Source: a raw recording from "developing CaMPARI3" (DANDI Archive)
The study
CaMPARI is a fluorescent calcium sensor that violet light converts permanently from green to red while calcium is high, marking active neurons. Its fluorescence also dims reversibly on binding calcium, opposite in sign to GCaMP. To develop CaMPARI3, the authors expressed CaMPARI1 and candidate variants in mice with viral vectors and compared them by two-photon imaging of living visual cortex.

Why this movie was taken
It is one of many recordings made to compare variants. Mouse phpV17-1 (P60, sex not recorded) expresses CaMPARI1 variant 17 after retro-orbital injection of a PHP.N-capsid virus. It was recorded during visual stimulation, type and timing not stored; 950 nm, 160 µm deep by the recording's name. Left: fluorescence. Right: same area, fall below each pixel's 85th percentile in the clip, in noise units; white means dimming. The clip lasts 59.6 s: 150 frames, each averaging 12 raw frames (about 0.4 s). It is a smoothed, 2-fold enlarged crop of a larger field, placed using the authors' traces, so not a random sample. No scale; no motion or bleaching correction. Faint flickering mottle is noise; movement, bleaching, stray light or vessel shadows can also show.

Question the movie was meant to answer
Does this variant's fluorescence change in cells of the visual cortex during the recording, and if so where, when and for how long?

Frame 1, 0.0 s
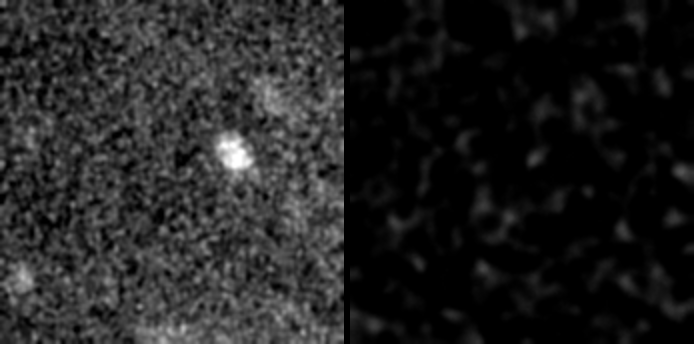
The tissue is visual cortex in a living mouse, 160 µm down, probably upper layer 2/3, where neurons receive visual input and fire in brief bursts. When a neuron spikes, voltage-gated channels admit calcium, which pumps and buffers then clear over roughly a second or so in cortical somata. The virus, carried in by the blood, has made scattered cells produce CaMPARI1 variant 17. At rest, with little calcium bound, the unconverted sensor is at its brightest; calcium binding dims it, and release lets it recover. Visual stimulation therefore tests whether this variant reports activity as transient dimming confined to a cell. Lasting red conversion would need violet light and is a separate readout.

One compact cell body stands out, probably a neuron expressing strongly. It shows no clear dark nucleus, so the sensor may fill the nucleus, or the focal plane may miss it. Fainter patches to either side may be dim or out-of-focus cells, or neuropil. The bright cell shows no distinct dimming in the fall map, which holds only scattered mottle like noise. That fits a low-calcium state relative to the rest of the clip, but one frame cannot exclude steady calcium or a cell that never responds.

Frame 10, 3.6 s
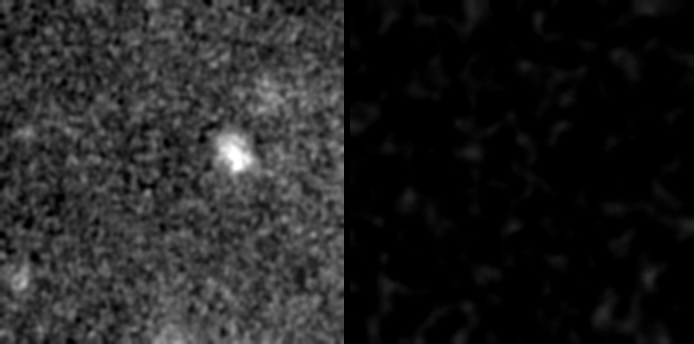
The strongly expressing cell shows no calcium response over these 3.6 s. Its soma stays bright in every frame, and the fall map has no soma-shaped patch of dimming over it. A burst of spikes large enough for this variant to report should dim the whole soma across several 0.4 s frames: somatic calcium clears over about a second, and purified CaMPARI1 lets calcium go more slowly still, at 0.29 per second, or a time constant near 3.4 s [PMC6202339]. This variant's own rate is not known. The cell is therefore probably near rest, although single spikes could be lost in the noise, and a steadily raised calcium level would also look flat.

By the end the soma's upper part looks slightly dimmer than its lower part, but no matching dimming appears in the map, so noise or a small shift in focus is likelier than local calcium entry.

The fainter patches above and to one side of the cell, and far off on the other side, recur in the same places. They are therefore probably real, weakly expressing or out-of-focus cells, and neither shows a distinct response.

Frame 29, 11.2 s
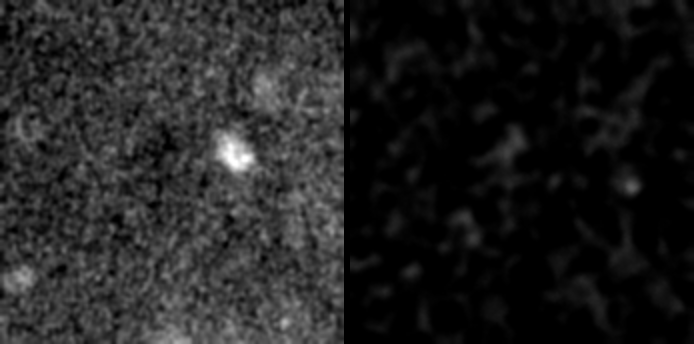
The strongly expressing cell shows no transient calcium response through 11.2 s, but its brightness is not constant. The soma is brightest so far near 6.4 s, loses almost a fifth of that by 9.6 s, and regains about half the loss by 11.2 s. The fall is similar across the soma, and the fall map stays nearly empty over it, because the cell is sinking from an unusually bright state rather than dipping below its usual level. A modest calcium rise could do this, yet a small change in focus or early loss of sensor brightness would look the same, so no response can be claimed.

The weaker patches persist without dimming. By 11.2 s the fall map's brightest spots lie in tissue beside the bright cell, where no labelled soma is visible. One coincides with a darker stretch of neuropil. Neuropil calcium could dim the sensor there, but a single frame is equally explained by noise or a slight movement.

A faint strand leaves the soma at 7.2 s, possibly a proximal dendrite briefly in focus, but it does not persist.

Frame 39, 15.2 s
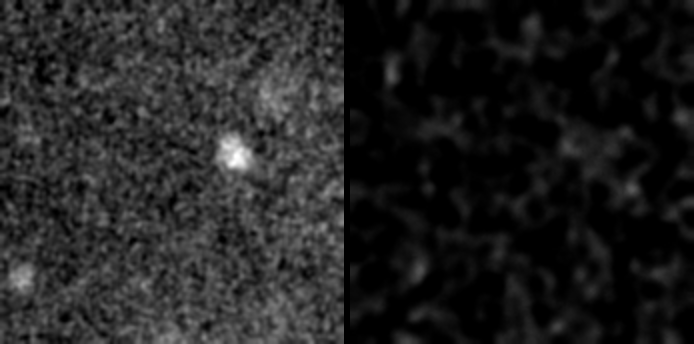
The strongly expressing cell may be starting a small calcium rise at 15.2 s, but the evidence is weak. Its soma brightens to a local peak at 14.0 s, as expected when little of the sensor has calcium bound, then loses about 17% of that by 15.2 s. The loss is similar in every part of the soma, as a real rise would give, and a faint patch in the fall map overlaps the soma for the first time. If spikes had opened calcium channels, the dimming should last over the next few frames. However, the patch spills into neighbouring tissue and is no stronger than mottle elsewhere, and the soma fell almost as low at 9.6 s without a response developing. A slight focus shift or noise therefore explains it equally well.

The spots beside the cell at 11.2 s do not persist, which weakens the neuropil-calcium reading. The weaker patch above the cell becomes more diffuse after 12.4 s without clear dimming in the map, probably through focus or noise. The distant weak cell stays steady.

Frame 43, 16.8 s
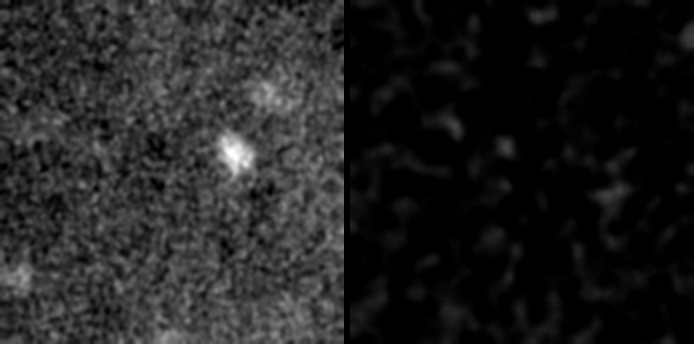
The possible calcium rise at 15.2 s does not develop, so it was probably noise or a small focus shift. If spikes had loaded the soma with calcium, the sensor should have stayed dim for several frames while pumps and buffers cleared it. Instead the strongly expressing cell looks fully bright by 16.0 s, and the weak patch over it in the fall map fades with the mottle around it. Rapid recovery from a tiny response cannot be excluded.

From 16.4 s the soma shows a short tapered extension on its lower side, possibly the base of a dendrite coming into focus. Meanwhile the patch above becomes more compact, and the distant weak cell looks fainter without clear dimming in the map. Such mixed changes suggest slight tissue movement rather than shared activity. The map's clearest spots at 16.8 s lie over dark neuropil beside the cell, with no labelled soma there, so neuropil calcium remains unproven.

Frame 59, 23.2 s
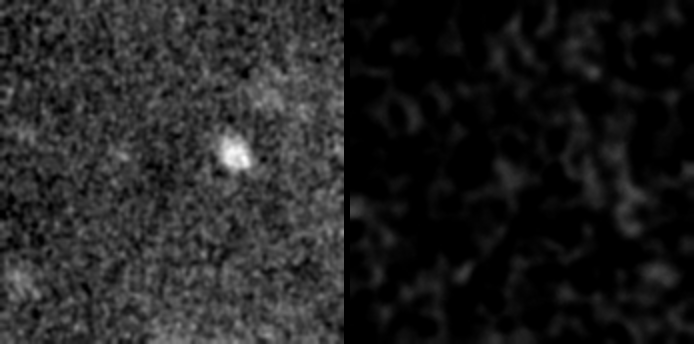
The strongly expressing cell still shows no convincing calcium response, now through 23.2 s. Its soma dips by about 8% at 17.6 to 18.0 s, but the loss is almost entirely on one side, which a slight sideways or focus shift explains better than calcium, since calcium entering with spikes should dim the whole soma. From 20.0 to 22.0 s the soma is bright again and the fall map is almost empty over it, so most of its sensor is probably calcium-free. It does not regain the brightness it had at 4 to 8 s, perhaps through focus or a little bleaching. This quick return after each small dip supports treating the weak patch at 15.2 s as noise or movement.

At 23.2 s the soma looks slightly smaller and dimmer, and a faint streak in the map touches its lower part. The streak runs on into neighbouring neuropil, while a stronger one lies beside the cell and mottle rises across much of the field. The two weaker patches also look fainter. Shared neuropil activity could do this, but a spike-driven rise should be centred on the soma, so slight movement or noise is likelier.

The tapered extension below the soma is clear again near 20.8 s and faint by 22.4 s, leaving the dendrite reading unproven.

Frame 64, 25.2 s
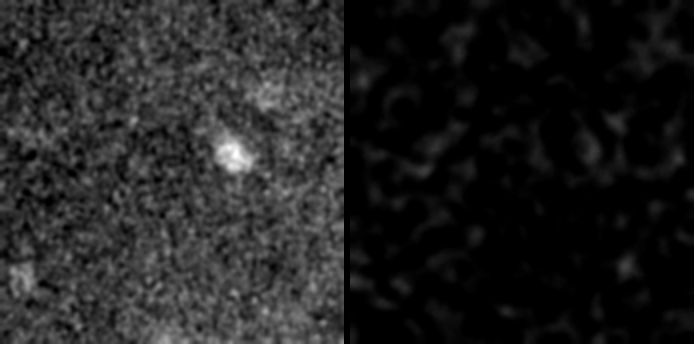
The strongly expressing cell still shows no convincing calcium response, now through 25.2 s, and the possible change at 23.2 s does not grow into one. The streaks beside it and below it linger at 23.6 s but have broken up by 24.0 s, while the soma stays bright and looks slightly fuller at 24.0 to 24.4 s. Neuropil calcium could rise and clear that fast, but the streaks follow no labelled process and the smoothing could carry noise across neighbouring frames, so noise or movement remains likelier.

By 25.2 s a faint patch in the fall map overlaps the soma, mostly along one upper edge, while a dim extension appears on the opposite upper side. Spikes should dim the whole soma, so this one-sided pattern suggests the cell shifted slightly, although the onset of a small response cannot yet be excluded. The extension may be a proximal dendrite. Both weaker patches persist, and the distant cell looks more compact, without matching dimming.

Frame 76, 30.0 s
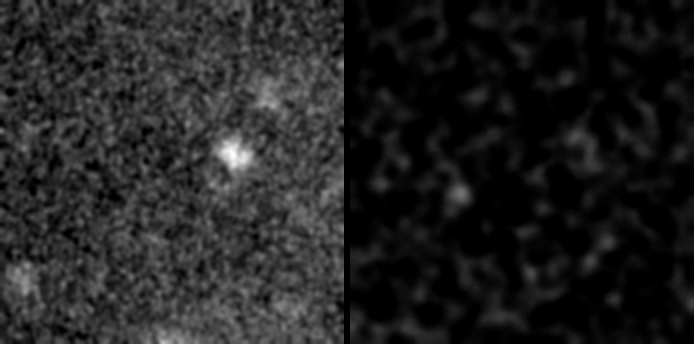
The strongly expressing cell shows a brief dip that does not last, then begins another at 30.0 s. The overlap seen at 25.2 s deepens to about a 13% loss of soma brightness at 25.6 s and is gone by 26.8 s. The upper part and one side lose more than a fifth while the rest loses under a tenth, the patch is barely stronger than mottle elsewhere, and it clears within about a second, faster than CaMPARI1 protein releases calcium. A slight shift of the cell therefore remains likelier than a burst, although this variant's release rate is unknown.

From 26.8 to 28.8 s the soma is bright and full. It then loses about 15% by 30.0 s, when a curved patch in the fall map again overlaps it, mainly the upper side, and the soma looks smaller and more irregular. All parts of the soma have dimmed, which a calcium rise would require, but the patch is still weaker than a spot over neuropil away from the cell. To count as a response it would have to deepen and last.

Neuropil spots such as those at 26.8 and 30.0 s lie over no labelled soma, and the first is gone by 27.6 s. Both weaker cells or patches persist, varying in sharpness without matching dimming.

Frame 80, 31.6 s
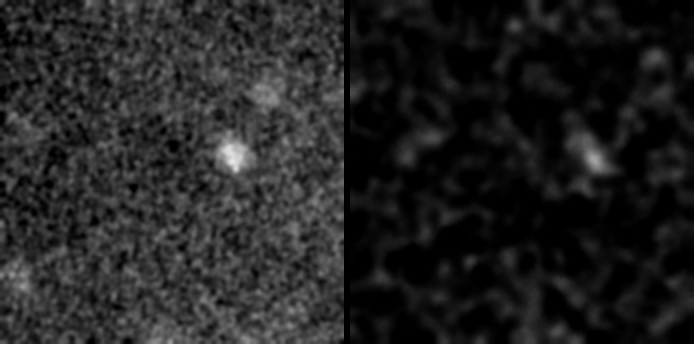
The strongly expressing cell may now be entering a calcium rise, the best candidate so far. Unlike the earlier dips, which reversed within about a second, the dimming that began near 29.6 s persists, and by 31.6 s the soma has lost about 23% of its usual brightness. The fall map's patch gains a stronger focus by 30.8 s and is the clearest dimming in the field at 31.6 s, across much of the soma. If spikes are opening calcium channels repeatedly, calcium would load the sensor faster than it is released and dim it progressively. The 30.0 s patch could therefore be the onset.

Every part of the soma has dimmed, but one side has lost more than twice as much as the other, so a shift or focus change remains possible. The surrounding tissue also darkens slightly over the same seconds and mottle rises across the map. That weak shared change could be neuropil calcium, less light or a slight change of focus; it is far smaller than the loss in the soma. Smoothing may also make the onset look more gradual. The distant weak cell looks fainter at 31.6 s, within its usual variation. A real response should recover in place.

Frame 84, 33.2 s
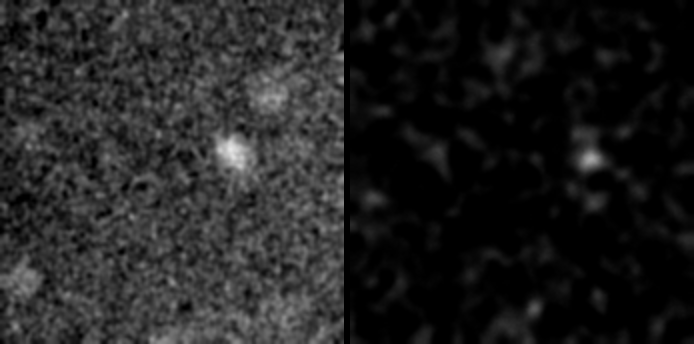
The strongly expressing cell probably is in a calcium rise, because the dimming is deeper and longer than any earlier dip. The soma reaches its lowest brightness at 32.0 s, about 26% below its usual level, and is still 23% down at 33.2 s, a plateau with at most a slight recovery. This does not require continued spiking: purified CaMPARI1 releases calcium with a time constant near 3.4 s [PMC6202339], so one burst could leave the sensor dim for seconds. Repeated spiking would also do it, and the gradual fall over about 2.5 s favours more than one brief burst.

Nearly the whole soma dims, by some 15% on one side and 30 to 40% on the other, while the map's streak tightens into a compact spot on the deeper side. A sideways shift alone cannot dim the entire soma, but a change in depth could, and uneven loss suggests some movement.

The response is strongest in this cell but not perfectly isolated. The surrounding tissue is also slightly darker at 32.0 s than at any earlier time, then recovers by 33.2 s, and a faint patch at the edge of the crop weakens. The weak patch above the cell does not dim, which argues against a simple loss of light, although it does not exclude local movement.

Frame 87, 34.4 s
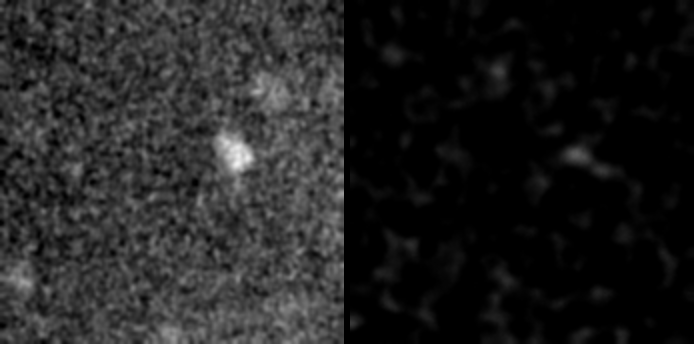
The strongly expressing cell is probably recovering from its calcium rise, as calcium entry slows and the sensor releases calcium and brightens. The soma's loss shrinks from about 23% at 33.2 s to 15% at 34.0 s and 14% at 34.4 s, when the soma looks fuller and brighter. Recovery is therefore only about half complete some 2.4 s after the lowest point. That pace suits slow release by a CaMPARI1-type sensor better than somatic calcium clearance alone, and the return of brightness in the same cell strengthens the calcium reading.

The remaining dimming has changed sides. At 34.0 and 34.4 s a weaker oblique streak crosses the soma, and the side that was deepest at 32.0 s has almost recovered while the other is about 23% down. Calcium spreads through a soma in well under a second, so this switch suggests that a small movement contributes. The faint extension below the soma is visible again, possibly a dendrite base, which would fit a slight change of focus. The surrounding tissue has also regained brightness, so part of the change may be shared. Neither weaker cell shows matching recovery.

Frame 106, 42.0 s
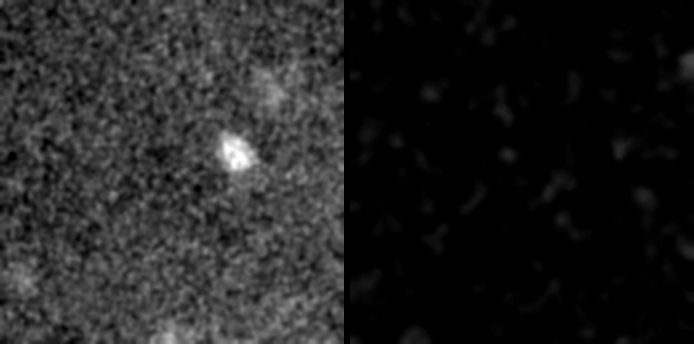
The strongly expressing cell has probably completed its recovery, with calcium cleared and the sensor back near its low-calcium brightness. The soma regains its usual level between 35.2 and 36.0 s, while the oblique streak is reduced to faint mottle, and it is compact and bright at 36.8 s, in essentially the same place. Return to baseline in place favours one bounded calcium episode, lasting roughly 6 s from 29.6 to 35.2 s including its onset and tail. A brief change of focus that reversed would also look like this, and a single event cannot separate the two.

No comparable second response follows. Faint dimming touches the soma at 38.4 s and a small spot lies within it at 39.6 s, when the soma is about 5% down and patchier, but both are no stronger than mottle elsewhere and are gone by 40.8 s.

The distant weak cell looks dimmer at 42.0 s, with a faint patch of the map over it. That could be a small response, but noise or focus explains it as well.

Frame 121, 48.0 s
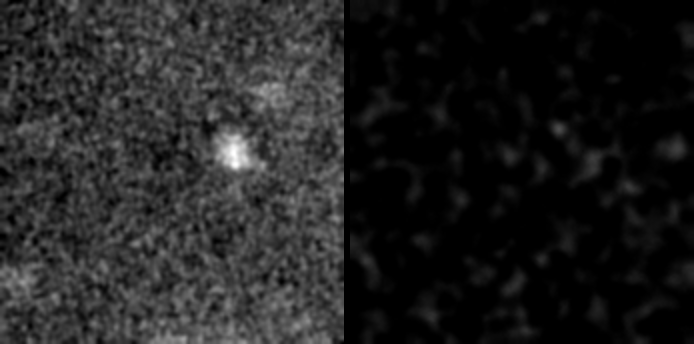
The strongly expressing cell stays near its low-calcium state until about 46.0 s, then may begin a second, weaker calcium rise. Its soma is brightest near 42.4 to 43.2 s, about 10% above its usual level, with almost no dimming over it in the fall map, which supports the completed recovery I described. It is at its usual level from 44.4 to 46.0 s. By 46.8 s it is about 11% down and a small streak over it is the clearest feature in the map; at 48.0 s it is still 8% down and a patch overlaps its lower part. Renewed spiking could be letting calcium in and dimming the sensor again.

The evidence is weaker than at 31.6 s. At 48.0 s the patch is no stronger than spots over unlabelled neuropil, mottle has risen across the field, and the distant weak cell also fades, with dimming at its edge at 47.2 s. Such shared change fits a slight focus shift or noise as well; a real rise should strengthen and stay centred on the soma.

The distant cell's possible response at 42.0 s is gone by 43.2 s, so it was probably noise.

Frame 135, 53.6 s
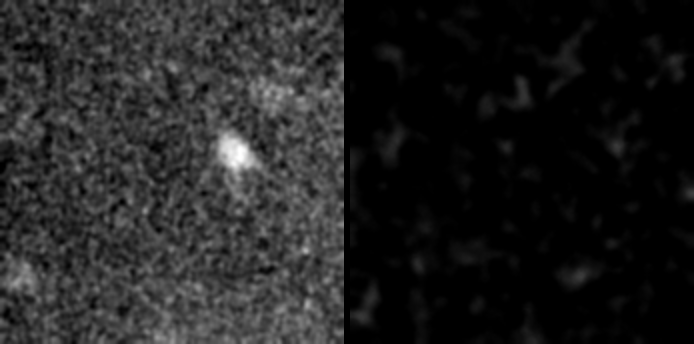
The strongly expressing cell's possible second rise deepens and then ends. The soma falls to about 16% below its usual level at 49.2 s, when the patch over it is the clearest feature of the fall map, and is back to normal by 50.4 s. If a short run of spikes let calcium in, this would be a small response of about 3 to 4 s in all. Most of the soma is involved, more in its lower part than its upper. However, the dip is little deeper than the one-sided dip at 25.6 s and well short of the episode at 32.0 s, and its last recovery, in about a second, is quicker than expected of a CaMPARI1-type sensor. It remains only possible, with a small movement the main alternative.

From 50.4 to 53.6 s no dimming over the soma builds up. A faint spot touches it at 52.8 s, but at 53.6 s the map is nearly empty there and the soma is full and bright.

The faint extension below the soma is clear again from 50.4 s and strongest near 53.6 s, and its return in the same place makes a dendrite base more likely. Both weaker cells or patches persist without matching dimming.

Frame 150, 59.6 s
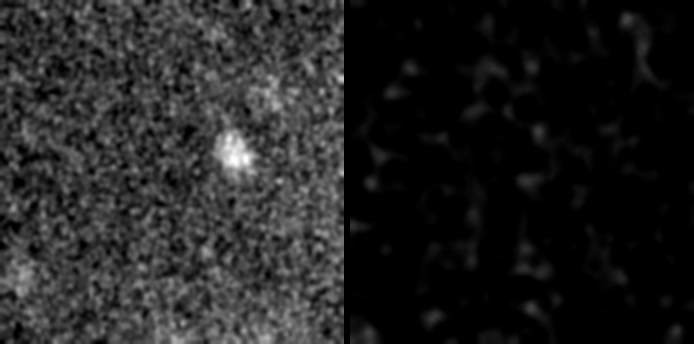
The strongly expressing cell ends the clip in its low-calcium state, with no third response after 53.6 s. Its soma stays bright and in place, so most of its sensor is probably calcium-free. Faint dimming overlaps it at 58.4 s, when its upper part looks weaker and the soma is about 7% down, but this is no stronger than mottle elsewhere and is gone by 59.6 s. A spot beside the soma at 54.4 s lies over dark neuropil and does not last. Both weaker cells or patches vary in sharpness without matching dimming; the grainier last frame probably reflects less smoothing at the clip's end.

Over the minute, this variant therefore gives one probable response, about 29.6 to 35.2 s with its lowest point at 32.0 s, much the strongest in the bright cell, with only a doubtful second from about 46.4 to 50 s. The soma is about 10% brighter in the first 8 s than later, but from then on it returns to the same level after each dip, which supports reversible calcium binding over bleaching for the main event. Still, one uneven, unrepeated episode, accompanied by a slight darkening of the tissue around it, cannot exclude movement, and without stimulus timing it cannot be tied to vision.

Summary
In visual cortex, spiking opens voltage-gated channels that admit calcium; pumps and buffers then clear it. Calcium binding dims CaMPARI1 variant 17 and release lets it rebrighten, so activity should appear as a soma-wide fall that may last seconds. One strongly expressing cell, probably a layer 2/3 neuron, dominates the field; weaker patches above it and far to one side may be dim or out-of-focus cells. The bright soma is about 10% brighter in the first 8 s than later, and shows short dips of 8 to 13% (15.2, 17.6 and 25.6 s) that are not convincing responses. From 29.6 s it dims, reaching 26% below its usual level at 32.0 s, is still 14% down at 34.4 s and is back by about 35.6 s. This is probably a calcium rise followed by recovery, although the loss is uneven, the deeper side switches, and the surrounding tissue darkens slightly at the same time, so a small reversible movement could mimic or add to it. A weaker fall of about 16% at 49.2 s is doubtful. At 59.6 s the cell is bright and in place, against lasting bleaching.

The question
Partly answered. The variant's fluorescence probably falls once in one cell, the strongly expressing soma, from about 29.6 to 35.2 s. Frames from 31.6 to 33.2 s show it best, and those from 34.0 to 36.8 s show recovery in place. A second fall from about 46.4 to 50 s is only possible. The weaker cells show no convincing response, but may be too faint to reveal one. The excerpt was chosen using the authors' traces, so the presence of a clear dip is not independent evidence. Without motion correction, movement remains possible: in another recording from this mouse, several cells and the background lost brightness together and stayed dim, as after a focus change. Nothing links the fall to vision. In recordings of the same variant from two other mice, the background and some cells vary with an 8 s period, which may reflect repeated stimulation; here no such rhythm stands out reliably. One cell cannot establish the variant's sensitivity.

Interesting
1. The probable response lasts about 6 s, and takes more than 2 s to fall. Purified CaMPARI1 releases calcium at 0.29 per second, a time constant near 3.4 s [PMC6202339], so slow release could explain the long recovery without continued spiking, while the gradual fall hints at repeated spikes. Variant 17's own rate is unknown. Confidence is low to moderate. Simultaneous patch recording and faster imaging would separate them, with purified protein giving the release rate.

2. Nearly the whole soma dims, but by about 15% on one side and 40% on the other at 32.0 s, and by 34.0 s the pattern has reversed. Calcium should even out across a soma in under a second, so some movement probably contributes; delayed responses of sensor in the nucleus are a less likely alternative. Confidence is low. A nuclear marker in a second channel, volume imaging and motion correction would test this.

3. A faint extension below the soma recurs in the same place, clearest around 20.8, 34.4, 41 and 50 to 54 s, and nearly lost at 31.2 to 32.0 s when the soma is dimmest. It may be the base of a dendrite that either dims with the soma or moves in and out of focus. Confidence is moderate for a process, low for a dendrite. A z-stack with a structural marker would decide.

